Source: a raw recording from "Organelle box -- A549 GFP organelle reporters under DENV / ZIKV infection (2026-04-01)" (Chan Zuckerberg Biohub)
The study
Live human lung adenocarcinoma A549 cells, with one GFP-tagged organelle marker per well (SEC61B, TOMM20, EEA1 or CLTA), are imaged in 3D on a spinning-disk confocal, uninfected or after adding dengue or Zika virus.

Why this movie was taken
It is one field of a systematic collection (17 dengue, 17 Zika and 16 uninfected fields for this marker), made to compare organelles across conditions; it was not chosen for what it shows. Dengue-virus well C4. Left: GFP-EEA1, marking early endosomes, as a maximum projection that may not span the whole cell depth (gamma 0.7; brightest parts can saturate). Right: label-free phase reconstructed from brightfield, one plane. Four frames, at 0, 6, 12 and 18 h after the first; filming began a few hours after virus was added, dose not given. Scale 0.352 µm per pixel, each panel about 210 µm wide. No channel reports which cells are infected; no correction was added for bleaching, drift or focus. Cells can move, divide or detach unseen between frames.

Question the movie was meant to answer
In a well given dengue virus, do the distribution, number or brightness of EEA1 spots, or the cells' shape and coverage, change over 18 h, and how would that compare with uninfected and Zika wells?

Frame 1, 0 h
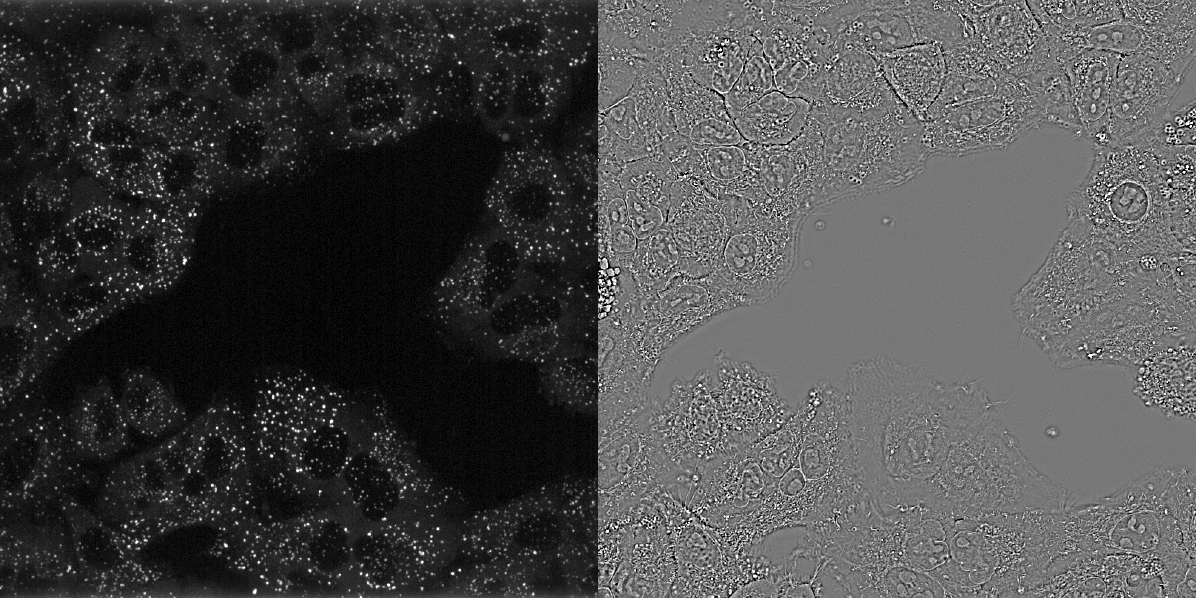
A549 cells, an epithelial line from lung adenocarcinoma, form a sheet around a cell-free gap, and GFP-EEA1 marks their early endosomes, the first sorting stations for material taken up at the surface. From other work, Rab5-GTP and the lipid PI3P recruit EEA1 from the cytosol, and it then tethers incoming vesicles so they can fuse. Cargo is recycled or passed to late endosomes as EEA1 leaves the membrane. In another epithelial line, dengue virus entered by clathrin-mediated endocytosis, mostly crossed Rab5-positive early endosomes, and fused mainly from Rab7-positive late endosomes within about 17 minutes of binding (PMC2592694); it then replicates on ER membranes. Filming began hours after virus addition, so the first wave of entry is probably largely over; the series mainly tests whether later infection alters endosomes or cell survival.

At this point the endosomal system looks intact: most cells hold many separate EEA1 spots through the cytoplasm, over a faint haze that fits a cytosolic pool, with nuclei largely excluding the signal. Cells differ, though. One at the lower gap margin carries spots about 1.7 times brighter than the field's typical spot but not measurably wider, so it probably holds more EEA1 per endosome, perhaps through higher expression, and this does not identify it as infected. Most cells are flat and attached, some extending thin lamellae into the gap, while a few are strongly granular, possibly stressed, and a highly refractile cluster at the far left looks like a dying cell or debris. This frame is the baseline, not evidence of a viral effect.

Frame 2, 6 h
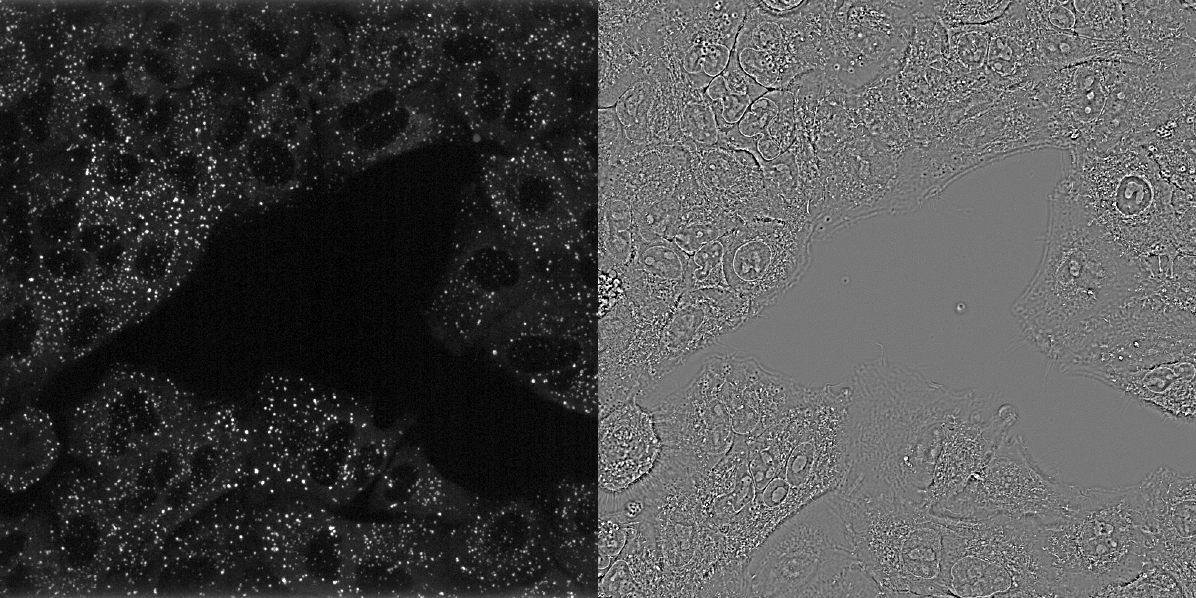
The sheet stays attached and mobile, with no sign so far of virus-induced collapse. The compact, granular pair at the lower gap margin appears to have spread into flat cells with visible nuclei, a rounded granular cell on the right margin has flattened in the same way, and a small opening below the pair is now covered, although cell identity is uncertain across 6 h. I earlier called such granular cells possibly stressed; this recovery fits reattachment or spreading after division better than dying. The main gap loses roughly 15% of its area as its edges advance unevenly, but it stays open.

The early endosomes remain numerous, separate spots throughout the cytoplasm, so EEA1 is still being recruited to membranes. The spots are somewhat brighter where the pair spread, perhaps because the endosomes are now less crowded. The neighbouring cell still carries brighter spots than most, but by a smaller margin, so the cell-to-cell difference lasts hours without being fixed.

At the far left, a rounded cell held by radiating retraction fibres keeps its endosomes near the periphery around a hazy centre without a clear dark nucleus. It is probably in mitosis, though detachment is possible. None of this identifies infection.

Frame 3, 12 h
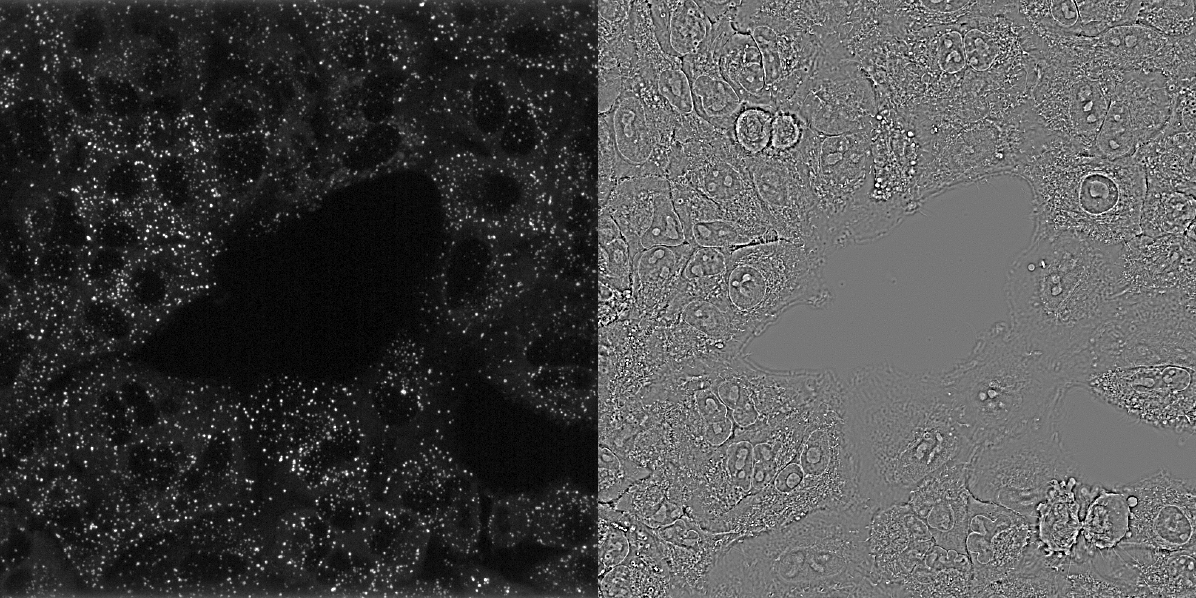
The sheet is now closing the gap. Cells from the lower and right margins have spread across and met, splitting it into two smaller openings, and the narrow left end has also filled in. Crawling, spreading and division probably all contribute, and such activity argues against widespread virus-induced loss at this stage.

Cells are still dividing. A tightly apposed rounded pair within the upper sheet looks like new daughters, and a blebbing pair at lower right, joined by a narrow waist, fits late cytokinesis, though dying cells also bleb. The rounded cell at far left has been replaced by flat cells, which supports mitosis over detachment. A column of coarse vesicles near the upper margin could be a stressed or retracting cell.

EEA1 still marks many separate endosomes with no general clumping or loss. In the bridging cell, small spots cluster between the nucleus and the gap edge, perhaps reflecting front-directed trafficking during migration. Uninfected wells could look the same.

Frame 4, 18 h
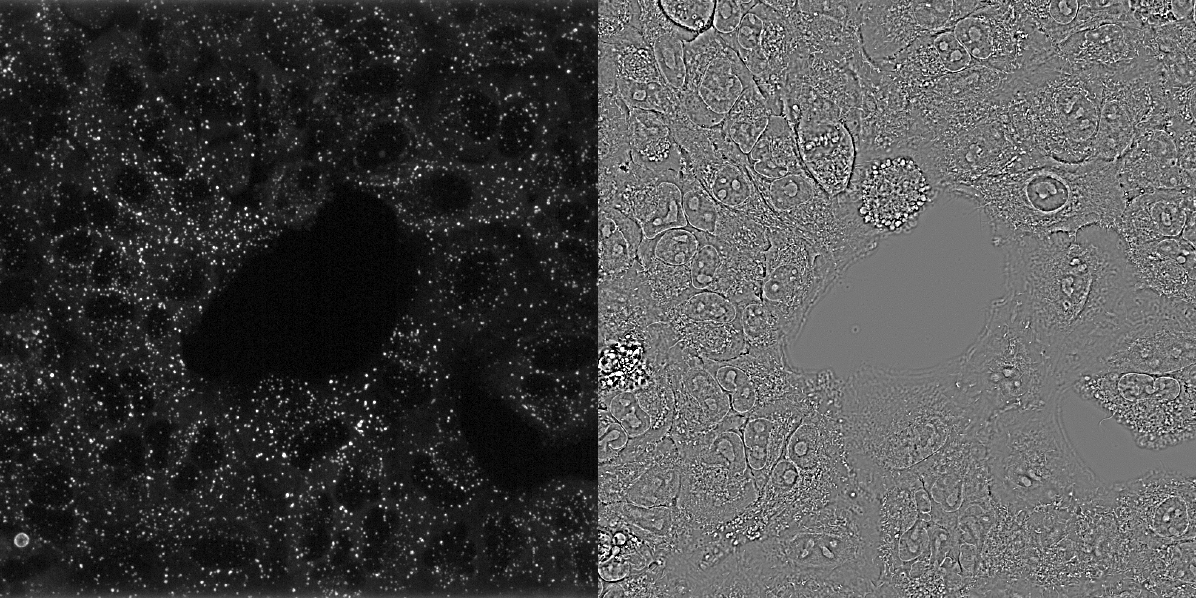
The sheet keeps slowly filling its gaps and its cells keep dividing, while a few individual cells deteriorate. Both openings lose about a quarter of their area, the main one as cells advance on its left and right margins. Flat cells replace both the blebbing and the apposed rounded pairs, which supports division over death for each. In the upper sheet, one narrow cell shows a bar about 12 µm long across its middle that excludes EEA1, with no nuclear outline; it is probably a metaphase plate.

Beside it at the gap margin, a cell packed with coarse vesicles has rounded up about 15 µm from the vesicle column, probably the same cell retracting. It shows mostly hazy EEA1 with small, faint spots, so the vesicles are probably not early endosomes; lysosomes, vacuoles, lipid droplets or surface blebs are candidates. Refractile clusters at far left look like dying cells or debris; the upper one resembles the cluster seen there since 0 h, so it need not be new. At the lower one, EEA1 outlines a ring about 4–5 µm wide around a refractile ball, perhaps an apoptotic body or a swollen endosome.

Elsewhere, endosomes remain numerous and separate, as dense and bright per spot as before. The bridging cell keeps its patch between nucleus and gap edge, with the same spacing but brighter spots, so front-directed trafficking stays possible. An uninfected field also carries refractile dying clusters, so these few sick cells are not a sign of infection by themselves.

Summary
EEA1 marks early endosomes, where internalised cargo is sorted for recycling or degradation; other work shows that Rab5-GTP and PI3P recruit it from the cytosol. Across all four frames, these A549 cells keep many separate EEA1 spots through the cytoplasm, with a faint haze and dark nuclei, so the compartment persists while the sheet reorganises.

At 0 h the sheet borders a large gap. By 6 h a compact pair at the lower margin and a granular cell at the right margin appear to have spread flat, and a cell at far left has rounded, probably for mitosis. Between 6 and 12 h cells meet across the gap and split it in two. New rounded pairs at 12 h are replaced by flat cells at 18 h, which fits completed division, and another cell is then probably in metaphase. Both openings shrink by about a quarter from 12 to 18 h. A coarsely vesiculated cell seen at 12 h probably rounds up by 18 h. A refractile, dying-looking cluster sits at the far left from the start, and a second is clear at 18 h.

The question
The movie answers partly. Over 18 h, EEA1 spots show no general loss, clumping or relocation: spot density per cell-covered area stays near 75 per 1000 µm², and typical spot brightness and width change by only a few percent, where a 20% dimming would have been detected. Coverage rises from about 72% to 88%, most between 6 and 12 h, with only isolated deterioration.

Five comparison fields give little sign of a dengue effect. Coverage rises in all of them: two uninfected (53 to 80%, 52 to 73%), two Zika (68 to 87%, 78 to 93%) and one from another dengue well (47 to 59%). Spot density rises slightly in both uninfected and one Zika field and is nearly flat in the other; only the other dengue field falls, by about 14%, with spots about 10% dimmer. That is one sparser field and may be ordinary variation. Refractile dying clusters, rounded mitotic-looking cells and EEA1 rings also occur without virus. Infected cells are unmarked, and in other work fully dengue-2-infected A549 cultures still looked like mock cultures at 28 h (PMC3966871), so a normal appearance does not exclude infection. Matched measurements across all fields are still needed.

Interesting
1. The rounded, vesicle-packed cell at the upper margin (18 h) has only faint EEA1 spots, so its coarse vesicles are probably not early endosomes. They could be lysosomes, vacuoles, lipid droplets or surface blebs. An uninfected field holds a rounded cell ringed by similar beads at 0 h, with only flat cells there at 6 h, so this state may be neither viral nor fatal. Confidence is moderate; LAMP1, lipid-droplet and cell-death dyes with dengue NS3 or envelope staining would test this and any link to infection.

2. EEA1 outlines a ring about 4–5 µm wide at lower left (18 h), around a refractile ball in a dying-looking cluster. That favours an apoptotic body, perhaps one just engulfed, over a swollen endosome of a healthy cell. An uninfected field has comparable rings at 0 and 6 h, so this is not specific to dengue. Confidence is low; 3D stacks every few minutes, with a PI3P probe and annexin V, would separate these.

3. At the upper right margin, what seems to be one cell keeps a round, sharply outlined body about 14 µm wide in all four frames without visible division. It excludes EEA1, holds nucleolus-like bodies and is no larger than several neighbouring nuclei, so it is most likely an ordinary nucleus in a cell that has not divided; its strong outline may mean the nucleus is rounder or stiffer. Identity is moderately sure; live DNA dye plus frequent imaging would decide.

